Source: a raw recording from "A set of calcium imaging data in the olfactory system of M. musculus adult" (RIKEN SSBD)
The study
In vivo two-photon GCaMP imaging at several levels of the adult mouse olfactory system (sensory neurons, their axon terminals in glomeruli, mitral/tufted cells), comparing activity during nasal airflow and during odors at several dilutions.

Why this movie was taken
It is one trial of a concentration series with octylamine, 'Pna' (probably phenethylamine) and blanks. A living, tracheotomized mouse, with artificial sniffing (inferred, one cycle per 0.6 s), is given octylamine 1:300 (name and dilution inferred from the file label). Mitral/tufted cells, probably their dendrites in glomeruli (inferred), carry the calcium indicator GCaMP3. Both panels show the same 509 x 24 µm strip, 0.66 µm per pixel. Top, gray: fluorescence, lightly smoothed. Bottom: dF/F against the mean of 48-53 s, blurred by 4 µm: black no change, red +30%, yellow +80%, white +150% or more, blue -25%, cyan -50%. There are 207 frames, 0.106 s apart, each the mean of 3 scans, covering 48.0-69.8 s of a 73 s recording. Stimulus times are not recorded; odor onset near 55 s is only inferred, and offset is unknown. Motion and bleaching are uncorrected, and detector offset is not subtracted.

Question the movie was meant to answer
Does calcium in the strip change around the odor period or with the sniff cycle, and if so where, when and in which direction?

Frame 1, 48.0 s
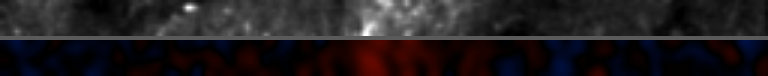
Mitral and tufted cells, the olfactory bulb's output neurons, are being watched before the inferred odor onset, and one region is already active. Each cell typically sends an apical dendrite into a single glomerulus, where axons of sensory neurons sharing one receptor type release glutamate onto it. Depolarization and spiking admit calcium, which brightens GCaMP3. Periglomerular and granule cells inhibit these neurons, so in other recordings odors can suppress as well as excite them. Nasal airflow alone can also drive them, since many sensory neurons respond to mechanical pressure. The tracheotomy separates breathing from nasal flow, letting artificial sniffs set the rhythm; octylamine will test how odor changes it.

The brightest neuropil, near the middle of the strip, is probably the dendritic tuft of one glomerulus, perhaps with neighbours. Its calcium signal is roughly 5-13% above its own 48-53 s mean, while the flanking tissue stays within weak, patchy deviations either way, probably mostly noise. Because that mean comes from the pre-odor period, the rise suggests that the central dendrites fluctuate without odor, possibly with each sniff. Spontaneous bursting or tissue motion could also explain it; one frame cannot show rhythm. The small, intense spot in the dimmer flank shows no matching rise, so its brightness need not mean activity.

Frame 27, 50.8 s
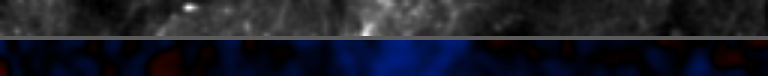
The central dendrites swing between high and low calcium about every 0.6 s before the inferred odor onset, so the opening rise was one phase of a rhythm. Their signal averages about 10% above reference at its peaks, near 48.1, 48.7, 49.3, 49.9 and 50.5 s, and about 10% below in the troughs between, including the one now.

The period matches the inferred sniff cycle. Airflow probably drives the tuft through pressure-sensitive sensory neurons, the main proposed source of breathing-locked bulb activity in other work (PMC8007577), with calcium clearance pulling it down between sniffs. No sniff record confirms the link.

The lows need not mean inhibition, because the reference averages over peaks and troughs. The flanks carry the same rhythm at only about 3-4% either way and slightly later, while the intense spot stays steady within about 1%. That argues against whole-field brightness changes, though not against local axial motion.

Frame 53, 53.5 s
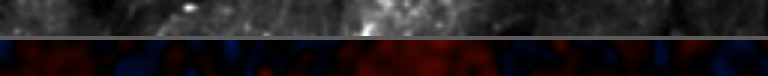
The central dendrites keep cycling their calcium without building toward a larger response, as expected if the inferred odor onset is still ahead. Their GCaMP3 signal peaks at 4-9% above reference near 51.1, 51.7, 52.2, 52.9 and 53.5 s and falls to roughly 11-12% below near 51.4, 52.0, 52.7 and 53.2 s.

Every cycle lasts about 0.6 s, the inferred sniff interval, which strengthens the airflow explanation: each sniff probably triggers glutamate release onto the tuft, and calcium then clears. Such regularity is unlike irregular spontaneous bursting.

The swing is again centered on the bright tuft. The dim flank toward the far end ripples only about 3% either way and peaks slightly under 0.1 s later, which argues against a uniform brightness change. Fine bright structures hold their lateral positions, though slight axial motion could still contribute. Any octylamine response must now exceed or alter this baseline rhythm.

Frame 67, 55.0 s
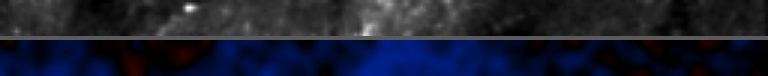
The central dendrites continue to rise and fall with every inferred sniff, which keeps airflow-driven activity the leading explanation. Their GCaMP3 signal is about 5-9% above reference near 53.5, 54.1 and 54.7 s, and roughly 11-14% low near 53.8, 54.5 and 55.0 s, with cycle length and size unchanged.

Each airflow pulse probably releases glutamate from mechanosensitive sensory axons, and calcium then falls. Swinging from high to low within 0.2-0.3 s is fast for GCaMP3, however, so small tissue movements tied to airflow may add to the swing.

At 54.5 and 55.0 s the low extends weakly into both flanks, while tissue around the intense spot does not follow. Comparable lows occurred earlier, so this is not odor-evoked inhibition, and no octylamine response is yet distinguishable.

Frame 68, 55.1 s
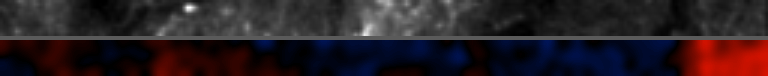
The dendrites at the far end of the strip, on the side away from the intense spot, suddenly take up calcium, the first change that clearly departs from the baseline rhythm. In about 0.1 s their GCaMP3 signal goes from near reference to roughly 25% above it, across all the tissue beyond a dark gap. That sharp border suggests a separate glomerulus, about 55 µm of it in view, whose mitral and tufted cells fire together on shared sensory input.

The timing fits octylamine reaching sensory neurons whose receptor binds it, with glutamate release then depolarizing the tuft. The onset time is itself inferred, however, and a spontaneous burst or airflow-driven event could look the same in one frame. Persistence or repetition with sniffs would favor odor.

The central dendrites do not join in; they remain slightly low while recovering from their trough. This selectivity argues against whole-field motion, though local axial movement remains possible.

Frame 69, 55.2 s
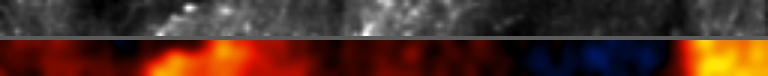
Octylamine now probably drives a second group of mitral and tufted dendrites, because the neuropil beside the intense spot jumps to roughly 40-65% above reference within about 0.1 s, its brightest parts averaging just over 50%. The rise spans about 100 µm and stops at a slanted edge matching the neuropil's own border, as expected if a glomerulus's dendrites share sensory input.

The far-end dendrites keep accumulating calcium, climbing from about 25% to 60-80%. They led by at most about one frame, perhaps because their sensory neurons bind the odor more strongly or meet it sooner. The outermost dendrites beyond the intense spot begin a weaker rise, to about 12%.

The central dendrites only recover from slightly low to slightly high, within their baseline swing. The dim tissue between them and the far end stays weakly low; lateral inhibition is possible, but similar dips preceded the response. Large, separate rises beside unchanged tissue make whole-field motion unlikely. A strong airflow-locked burst remains possible until later sniffs are seen.

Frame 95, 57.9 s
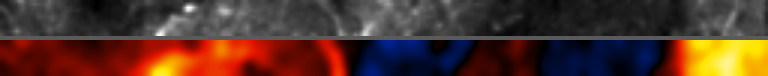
The mitral and tufted dendrites hold their calcium high for about 2.7 s, more than four inferred sniffs, and pulse with each one, which makes an octylamine response much likelier than a single airflow burst. The far-end tuft reaches roughly 135-145% above reference by 55.6-55.9 s, then declines from sniff to sniff to about 80-105%, as sensory adaptation or growing inhibition would produce. The group beside the intense spot keeps its extent, its hottest patch swinging between about 65 and 105%. The outermost dendrites join more weakly, peaking near 30% at 56.6 s before fading.

A thin curved process bordering the central tuft builds slowly: about 12% at 55.5 s, 25% by 56 s and 35-40% from 56.6 s. It is probably the dendrite of a responding cell.

The central tuft also responds briefly. Its sniff-averaged signal rises about 10% and its peaks reach 20-22% at 55.9 and 56.6 s, then it returns near baseline by 57.9 s. In a blank trial of the same field it rose to about 25% and faded only slowly over 5-6 s, so octylamine may curtail a response to airflow or residual odor, perhaps by lateral inhibition.

The dim tissue sits about 4% low and loses its small sniff ripple, while the central ripple persists. The blank spared that ripple, so odor-evoked suppression there is now plausible.

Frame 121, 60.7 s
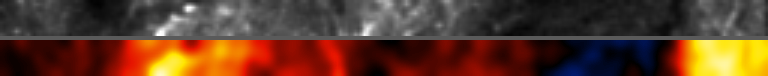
The responding mitral and tufted dendrites keep their calcium high with a clear pulse at every sniff, probably because each one renews the odor-driven sensory input. Beneath that pulse the far-end tuft is slowly running down: its peaks fall from about 112% at 58.3 s to 93% at 60.7 s and its troughs from about 80% to 60%, so sensory adaptation or growing inhibition probably adds to sniff phase. The hot patch beside the intense spot pulses similarly but holds its average near 80%, its brightest part passing 100%.

A different set of dendrites is recruited meanwhile. Just outside the slanted edge of the hot neuropil, a bright point at the border of the view and the slanted thin process beside it had stayed near 20%; from about 59.3 s the bright point climbs to nearly 50% with almost no sniff pulse. The ramp suggests slowly building excitation in separate cells, perhaps of a neighboring glomerulus.

The central tuft is weakly raised at the odor-driven highs and low between them, so a shared airflow rhythm is likely, though axial motion could contribute. Its curved bordering process stays about 30% up. The outermost dendrites sink from about 15% to 5%, suggesting a weaker input that adapts. The dim tissue remains about 4% low with almost no ripple, consistent with suppression.

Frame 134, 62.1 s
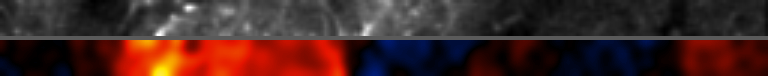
The far-end mitral and tufted dendrites lose their octylamine response while the group beside the intense spot briefly strengthens. The far-end signal is 50-75% at 61.0-61.3 s, about 30% at 61.7 s and 10% at 62.1 s. That exponential-like fall, with a time constant near 0.4 s, suggests that excitation has largely stopped and calcium is being cleared.

At 61.2-61.3 s the hot patch surges to about 110%, and the neuropil from there to the curved process jumps from about 15% to 35%, its strongest rise since odor onset. A second, smaller pulse follows at 61.8 s, then the hot patch starts to fall, to 65%. This flare coincides with the start of the far end's rapid fall. In blank and phenethylamine trials of the same field, responses also change abruptly near 61.4 s, so the odor valve probably closes then. A changed airflow or release from inhibition could cause the flare.

The slanted process and bright point just outside the hot neuropil's edge follow neither course; the point holds at about 50-60%. The sniff rhythm continues in the central tuft, which peaks near 14% at 61.3 s and is low at 62.1 s. The dim tissue is still about 2-3% low after the far end has nearly quieted, so any suppression outlasts that activity.

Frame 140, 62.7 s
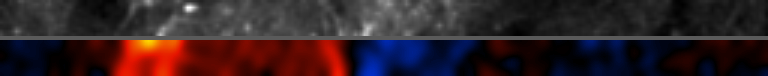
The original octylamine response beside the intense spot now collapses, about half a second after the far end's. The hot patch falls from about 65% above reference to 45% by 62.2 s and under 30% by 62.7 s, and the neuropil between it and the curved process from about 22% to 11%, with a small rebound at 62.4 s. Odor-driven input to these mitral and tufted dendrites is probably ending, while each sniff still adds a small pulse.

The central tuft supports that: it goes through a full cycle, about 10% low at 62.2 s, 8% high at 62.4 s and low again at 62.7 s. The far-end dendrites settle near reference with no clear rebound, so airflow alone apparently drives them little.

The dendrites just outside the slanted edge do not fall: their bright point stays near 40-55% and the slanted process near 20-25%. The brightest activity therefore passes from the hot neuropil to these neighboring, later-recruited dendrites. They may belong to other cells or another glomerulus, kept active by slower decay, continuing input or release from inhibition. The curved process declines only slightly, to about 25%.

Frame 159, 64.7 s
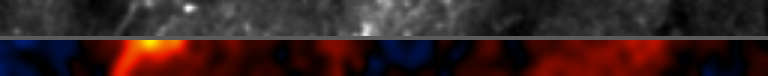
The mitral and tufted dendrites in the dim tissue before the far end, weakly low since the response began, now start to take up calcium while most others fall quiet. Their sniff-averaged GCaMP3 signal leaves its slightly low level at about 63.0 s, reaches about 6% by 63.7 s and 10-20% at 64.7 s. The rise covers about 90 µm and stops at the dark gap; the far end stays near reference, so this is probably a separate glomerulus.

A late rise after quiet suits rebound from inhibition, an odor-off response or delayed odor input. It starts 1.5-2 s after the probable odor offset, and neither the blank nor the weaker octylamine trial of the same field shows it, so it depends on the strong stimulus. Off-responses in mitral and tufted dendrites have been recorded in other mice and attributed to released inhibition (PMC13066794).

Meanwhile, the original hot patch is down to about 15%, the curved process falls from about 25% to 15% and its neighboring neuropil to about 5%. The dendrites beyond the slanted edge keep climbing instead, the bright point from about 50% to 65% and the thin process to about 30%, so they must still be receiving drive. The central tuft still fluctuates, so airflow probably continues.

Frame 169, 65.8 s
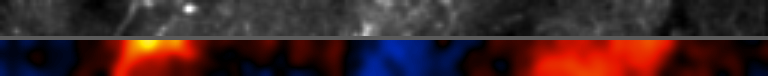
The mitral and tufted dendrites of the late-recruited group before the far end keep accumulating calcium, so their rise is a growing response and not a brief flicker. Their GCaMP3 signal climbs from about 15% above reference to roughly 30% over 1.1 s, locally up to 38%. This ramp is much slower than the far end's onset, so firing probably builds gradually over several sniffs.

The signal keeps rising even as the central tuft falls to its lows of about 10% at 65.2 and 65.8 s. That tuft briefly recovers at 65.5 s, consistent with continuing airflow, but the late group shows no clear pulse on each sniff.

The group is now well above its pre-odor level, so a simple end of inhibition is not enough; rebound firing, an odor-off response or delayed odor input would fit. Its steep edge at the dark gap, beside a far end only about 5% up, makes slow axial drift less likely. The dendrites outside the slanted edge also stay active, with the bright point near 65-70%, while the original hot patch beside them remains at about 15%. Late activity therefore continues in two separate places.

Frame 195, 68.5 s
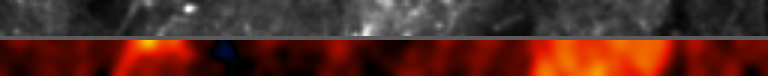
The mitral and tufted dendrites of the late-recruited group drive their calcium higher still, making theirs now the broadest strong response in the strip. Their sniff-averaged GCaMP3 signal climbs from about 30% to 50% above reference, and a pulse of about 4% either way emerges on it, with peaks near 50-55% at 67.6 and 68.2 s. Firing probably rises overall while sniffs begin to modulate it. Sharp edges on both sides again suggest one glomerulus. Rebound, an odor-off response or delayed input still cannot be separated.

The pulse runs roughly opposite to the central tuft, peaking in its troughs. Different glomeruli can prefer different sniff phases, and inhibition timed by early-firing glomeruli could also delay this group. Airflow-linked movement remains a lesser alternative, because the intense spot barely changes.

The far-end dendrites also become weakly active, at about 10-15%. Part of this could be slow drift or scattered light from the neighboring group. The dendrites beyond the slanted edge pass their maximum and begin to fade, the bright point from about 65% to 50%. They too peak during central troughs, unlike the original hot patch, which pulsed nearly with the center and is now near 12%. The central tuft keeps its roughly 10% swings.

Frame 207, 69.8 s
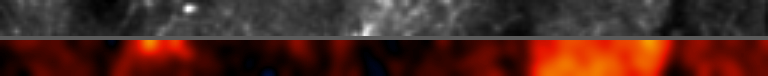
The late-recruited mitral and tufted dendrites reach a plateau, with sniff-averaged calcium about 50% above reference through the end of the movie and no sign of recovery. Several seconds of sustained elevation suggest continuing spiking. An odor-off response, rebound or delayed input remain possible without stimulus times. The dendrites outside the slanted edge fade further, the bright point to about 40%, while the far end stays weakly raised at about 15%.

The late group now carries a clear sniff pulse, about 6% either way: it peaks at 57-58% near 68.8 and 69.4 s, when the central tuft is about 5-9% low, and drops to about 40-45% near the central peaks. Opposite phases could mean different sniff-phase preferences. Small bright structures in the central tuft dim at 68.7 and 69.4 s together with the whole tuft and return in place, as in the pre-odor troughs, so this dimming does not by itself reveal displacement.

The late group's pulse comes about 0.2 s later in the cycle than its weak pre-odor ripple did. Movement of unchanged tissue would not easily shift phase this way, so a neuronal contribution is likely, although local axial motion cannot be excluded without a static marker.

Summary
Mitral and tufted cells receive glutamate from olfactory sensory axons within glomeruli; depolarization and spiking raise calcium, which GCaMP3 reports. Before 55 s, the central dendrites fluctuated about 10% either way every 0.6 s, the inferred sniff cycle, probably through airflow-driven input with possible tissue movement. At 55.1 s the far-end dendrites rose abruptly, and by 55.2 s the group beside the intense spot followed, probably because octylamine reached their sensory neurons. The far end reached about 140%, pulsed with each sniff, declined to 50-90% by 61 s, then fell to 10% by 62.1 s. The second group's hot patch held near 80%, flared at 61.3 s and fell to about 15% by 63.5 s. Neighboring dendrites just outside its slanted edge climbed from 59.3 s to about 65% at 66 s and were still raised at the end. The dim tissue before the far end, slightly low and without its ripple during the early response, rose from about 63.0 s to a plateau near 50%. The central tuft rose briefly, by about 10% on average, near 56 s. One odor thus produced outputs differing in place, onset and duration.

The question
The movie answers this largely yes. Calcium clearly changes around the inferred odor period: compare 55.0 s with 55.2 and 60.7 s for large, sharply bounded increases at the far end and beside the intense spot, and 64.7 with 69.8 s for a late increase elsewhere. The far-end response is absent in a blank trial of the same field and returns with weaker octylamine, which supports attribution to octylamine. The blank does raise the central tuft by about 25% and nearby neuropil by 15-20% from about 55.5 to 61.5 s, so airflow change or residual odor contributes there. The main direction is upward. The dim tissue's decrease is only about 4%, but its sniff ripple nearly disappears while the central one persists, and the blank shows no such loss; odor-evoked inhibition is therefore plausible. Sniff coupling is supported by the 0.6 s central swings throughout and by pulses riding on the odor responses. Local axial motion may contribute but is unlikely to explain regional differences in phase.

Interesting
1. The late group rises 1.5-2 s after the probable odor offset near 61.4 s, following seconds of weak lows. It could be rebound, an odor-off response or delayed input. Neither the blank nor the 1:2700 trial shows it, so it probably needs strong stimulation; off-responses attributed to released inhibition are known in mouse mitral and tufted dendrites (PMC13066794). I am confident of the rise, unsure of its cause. Varying odor duration with recorded valve times would test it; imaging sensory terminals would show whether input is delayed.

2. The brightest activity beside the intense spot changes hands. The hot patch decays soon after the far end, while dendrites 10-30 µm away, recruited before the probable offset, outlast both. In the weaker octylamine trial those neighbors responded during odor and fell with it. Lingering odor, release from inhibition or self-sustained dendritic excitation could explain the difference. Repeating both dilutions, local glutamate-receptor block and imaging sensory terminals would help.

3. The late group and the late-recruited neighbors peak during central troughs. The late group's pulse is also shifted about 0.2 s from its own pre-odor ripple, so I favor different sniff-phase tuning over movement alone. A static fluorophore in a second channel, recorded sniff pressure and pauses in airflow would test this.

